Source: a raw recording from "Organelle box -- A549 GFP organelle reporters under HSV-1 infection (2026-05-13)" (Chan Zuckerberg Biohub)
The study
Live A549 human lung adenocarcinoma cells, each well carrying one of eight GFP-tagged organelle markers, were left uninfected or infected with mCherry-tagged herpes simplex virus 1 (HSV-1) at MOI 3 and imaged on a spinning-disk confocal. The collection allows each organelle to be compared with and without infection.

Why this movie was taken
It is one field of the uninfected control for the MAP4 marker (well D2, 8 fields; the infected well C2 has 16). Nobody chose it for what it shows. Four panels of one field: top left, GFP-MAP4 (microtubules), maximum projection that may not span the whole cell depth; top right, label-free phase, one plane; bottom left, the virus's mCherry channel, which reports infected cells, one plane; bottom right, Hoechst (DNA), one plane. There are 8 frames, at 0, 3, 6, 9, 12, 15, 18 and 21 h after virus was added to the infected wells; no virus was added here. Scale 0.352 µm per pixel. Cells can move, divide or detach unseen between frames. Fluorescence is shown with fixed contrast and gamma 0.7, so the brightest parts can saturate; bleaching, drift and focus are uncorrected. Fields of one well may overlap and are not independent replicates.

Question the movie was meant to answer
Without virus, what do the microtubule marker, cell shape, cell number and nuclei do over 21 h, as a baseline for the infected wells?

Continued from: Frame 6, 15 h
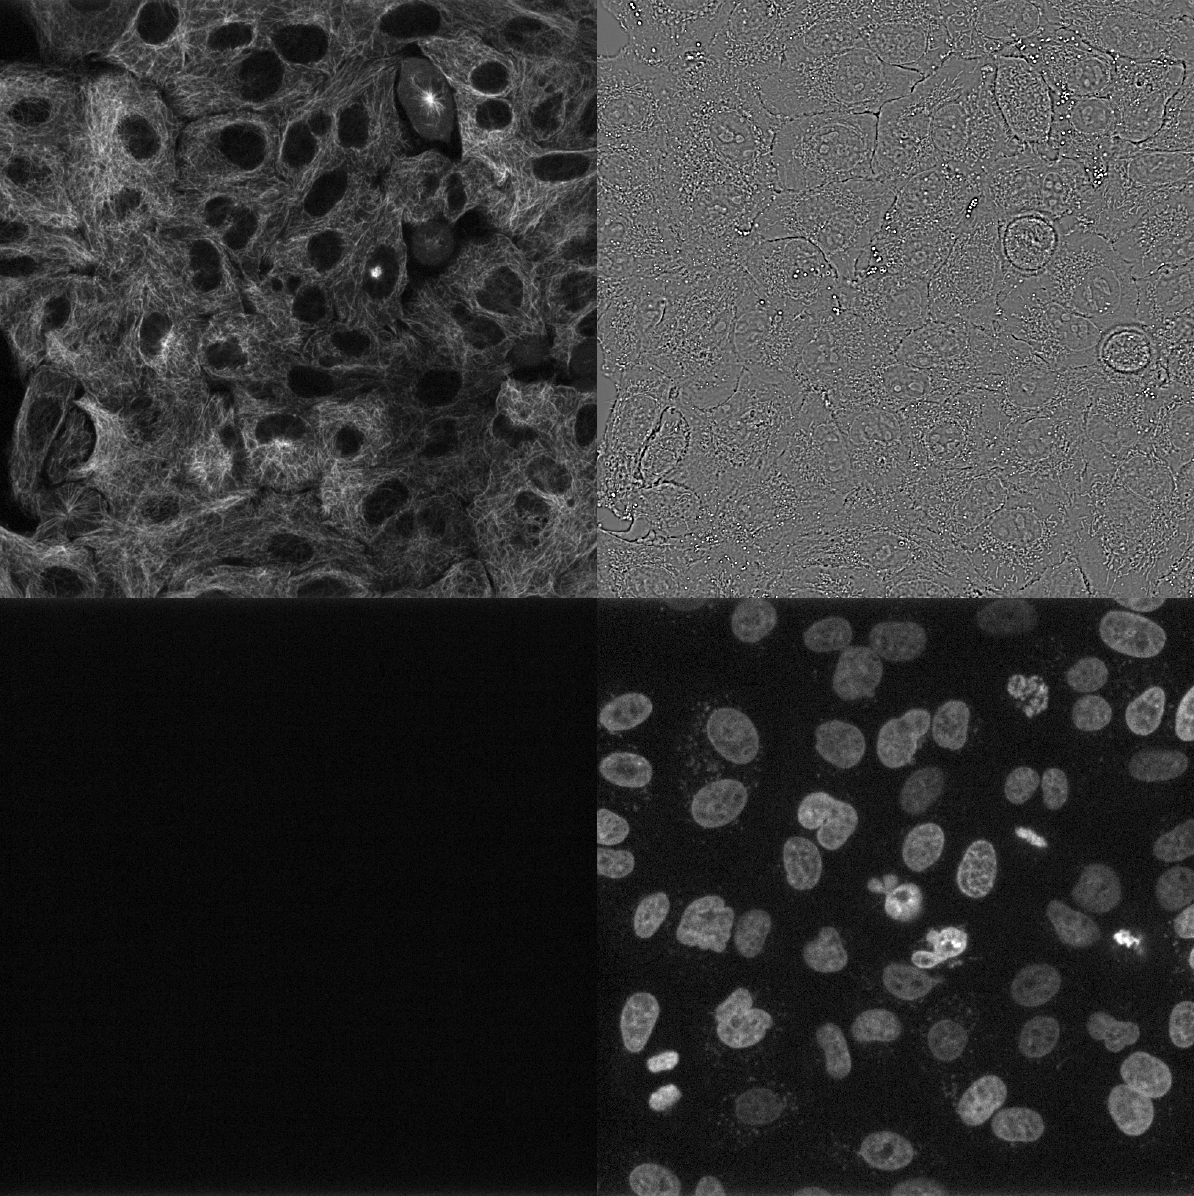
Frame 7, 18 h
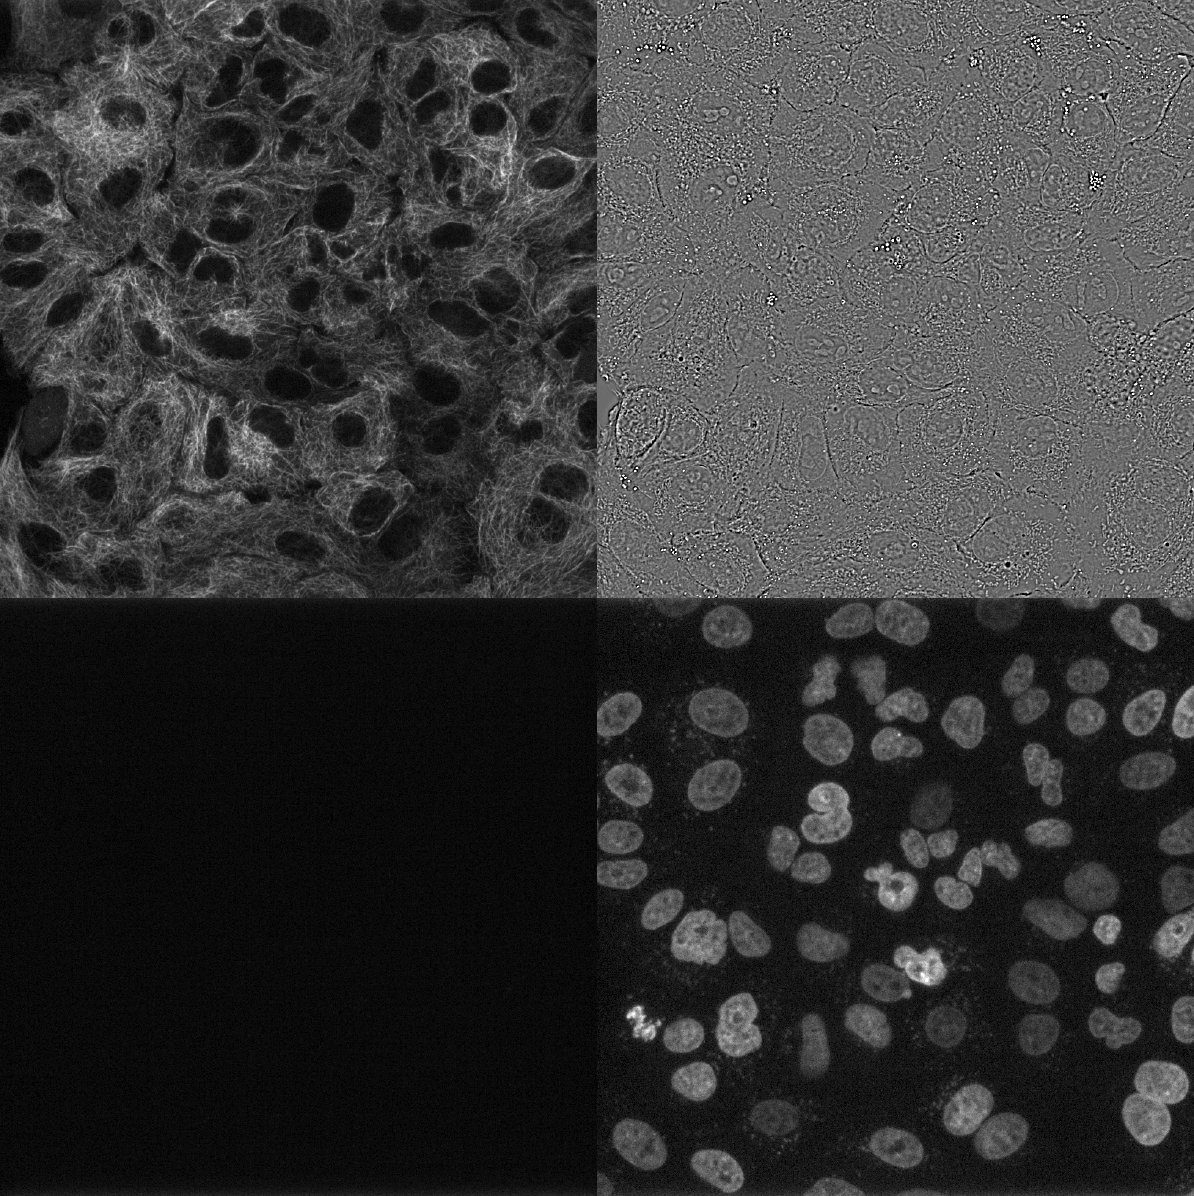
Uninfected cells keep proliferating as the sheet closes, and all five divisions seen at 15 h appear to have finished. The aster-bearing cell has given two similar nuclei about 10 µm apart, making a monopolar spindle unlikely. In the centre, three nuclei (the prophase cell, the metaphase cell and an interphase neighbour) are replaced by six small ones; exact pairings are uncertain, but three divisions fit best.

At least two more single nuclei nearer the top left have become pairs, so those mitoses probably passed unseen. One of these pairs is irregularly lobed, which suggests either recent nuclear reassembly or chromosome missegregation.

MAP4 filaments surround most new nuclei again, as expected once spindle tubulin returns to interphase arrays. The right-hand daughters remain small and Hoechst-bright, probably in earlier G1. At the left edge a formerly interphase cell has rounded up, with clumped chromosomes and diffuse MAP4, probably in prometaphase.

Both abnormal daughters persist, still with bright, misshapen nuclei. mCherry remains empty.

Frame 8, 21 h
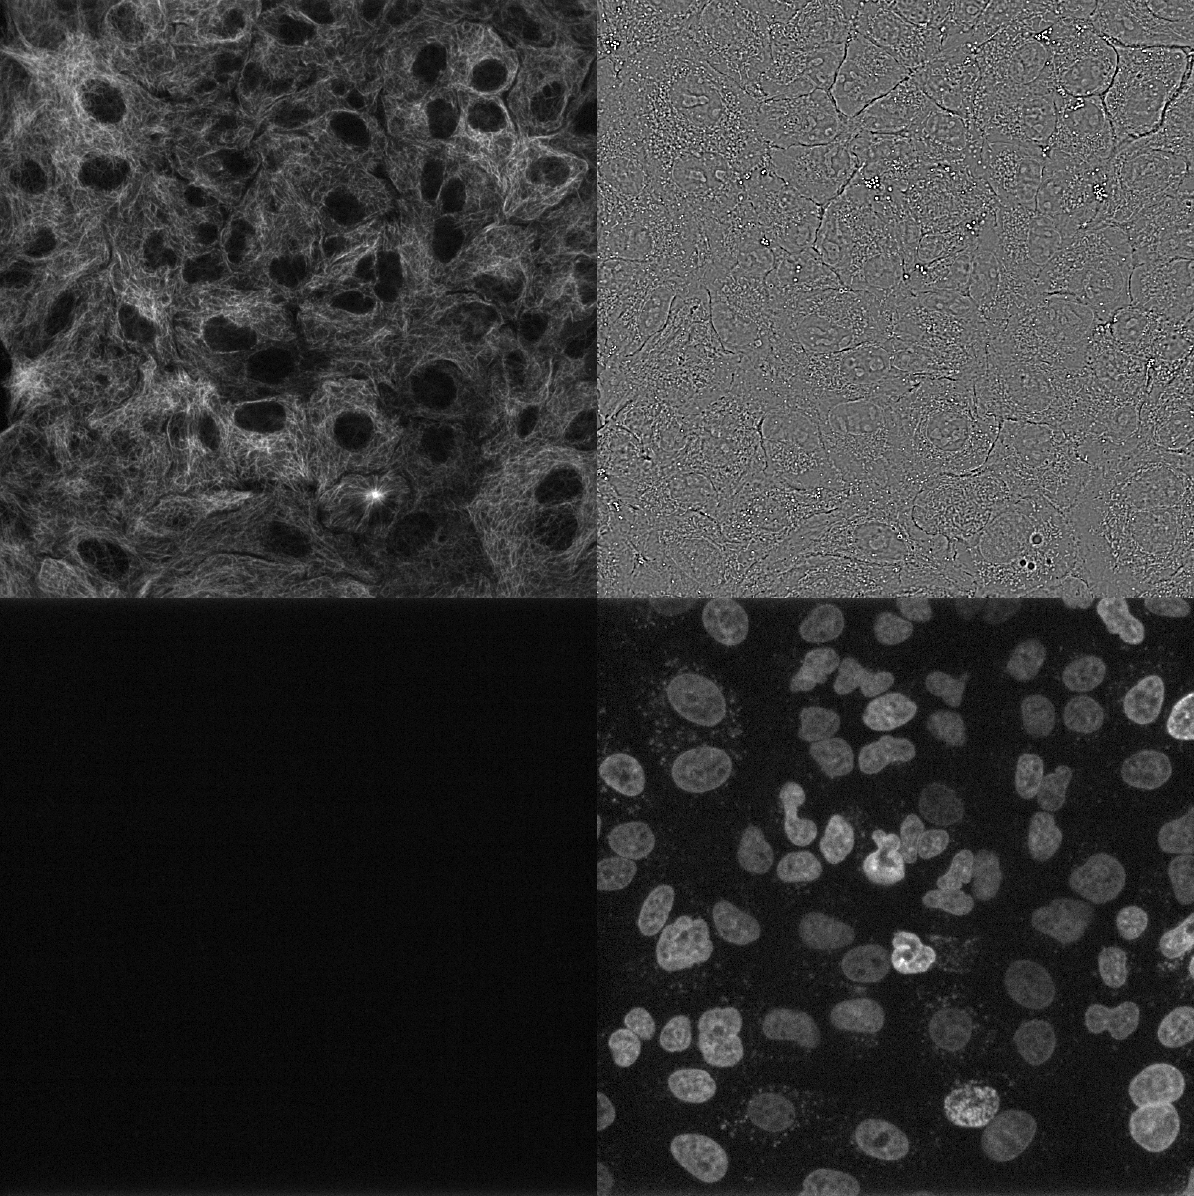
Uninfected cells are still entering and leaving mitosis in a now nearly closed sheet. In the lower part of the field, a nucleus that was smooth at 18 h has coarsely condensed chromatin, while its cell has replaced much of its MAP4 meshwork with one intense aster beside the nucleus. This fits prophase: maturing centrosomes probably nucleate more microtubules as the interphase array is dismantled. One focus may be two centrosomes not yet separated.

The clumped chromosomes at the left edge have given two small nuclei about 9 µm apart, supporting prometaphase at 18 h. MAP4 filaments fill that area again. Near the top, at least two large single nuclei have apparently become pairs, probably through unseen mitoses. The bright bilobed nucleus has become a dumbbell and an oval, from either division or separation of existing nuclei.

Both abnormal daughters persist, nuclei still misshapen. mCherry remains empty, so the baseline through 21 h is crowding, proliferation, brief mitotic microtubule remodelling and some nuclear abnormality without virus.

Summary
These A549 cells use one tubulin pool for two jobs: spreading and migrating in interphase, and separating chromosomes at mitosis. At 0 h they form flat islands with curved, MAP4-decorated microtubule meshworks and several abnormal nuclei. By 3–6 h they crawl into free substrate. A probably binucleate cell carries both nuclei forward with aligned microtubules behind its protrusion, about 16 µm in the first 3 h. It nearly stalls between 9 and 12 h, then moves again, its nuclei shifting a further 17–25 µm by 21 h.

Paired daughter nuclei imply unseen divisions by 6 and 9 h. Anaphase and metaphase are caught at 12 h, and five mitotic cells at 15 h. By the next frame after each, daughter nuclei have reformed among interphase meshworks, so this remodelling reverses within about 3 h. A rounded cell with clumped DNA at 0 h apparently divides faultily into two abnormal daughters that survive, one of them blebbing until at least 12 h. At 21 h the sheet is nearly closed, and another cell shows condensed chromatin beside a MAP4 aster, probably prophase.

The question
Partly answered. Without virus, interphase MAP4 stays filamentous in nearly all cells. Filaments are missing in mitotic or rounded cells (0, 12, 15 and 18 h), where meshworks return by the next frame, and in one flat interphase cell at the right edge, dim and smooth at every frame, probably a low expresser. Smooth, dim MAP4 alone is therefore not a sign of infection. Cells spread from islands covering about 54% of the field (0 h) into a crowded, flat sheet covering about 93% (21 h). Visible nuclei rise from about 50 to about 80, and two other fields of this well also gain nuclei and cover. Division contributes, but binucleate cells and movement across the field edge mean this is not a true cell count. Nuclei remain mostly smooth ovals, with a lobed or fragmented minority from the start. Nuclear Hoechst intensity falls by over a third without virus, from bleaching, dye loss or dilution, so dimming alone would not show infection. mCherry stays empty. One field at 3 h intervals cannot give division or death rates, or an infection effect.

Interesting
1. Diffuse MAP4 in rounded cells (0 and 12–18 h). The spindle may lie above the imaged depth, or mitotic phosphorylation may release MAP4: human MAP4 is phosphorylated at Ser787 during mitosis (PMC7479186), a site linked to its detachment from microtubules (PMC6743305). The bright asters and anaphase bundles show that binding is not lost at every stage. The observation is firm, the cause unknown; full-depth stacks with a tubulin label would separate them.

2. Survival with abnormal nuclei. Two bright, misshapen daughters persist to 21 h, and two probable binucleate cells show no division at the sampled times. p53 may arrest some: failed cytokinesis activates it in A549 (PMC5287111), although tetraploidy alone did not arrest human fibroblasts (PMC554097). Moderate confidence in persistence, low in mechanism; minute-scale lineage tracking with p21 and cell-cycle reporters would test it.

3. Hoechst puncta around some nuclei, including the migrating binucleate cell. They are few at 0 h, become steadily more numerous to 21 h, and also increase in two other uninfected fields. They could be dye in lysosomes, mitochondrial DNA, DNA debris or mycoplasma. The rise is clear, their identity is not; LAMP1 and mitochondrial co-labelling, a dye-free control and mycoplasma PCR would test it.

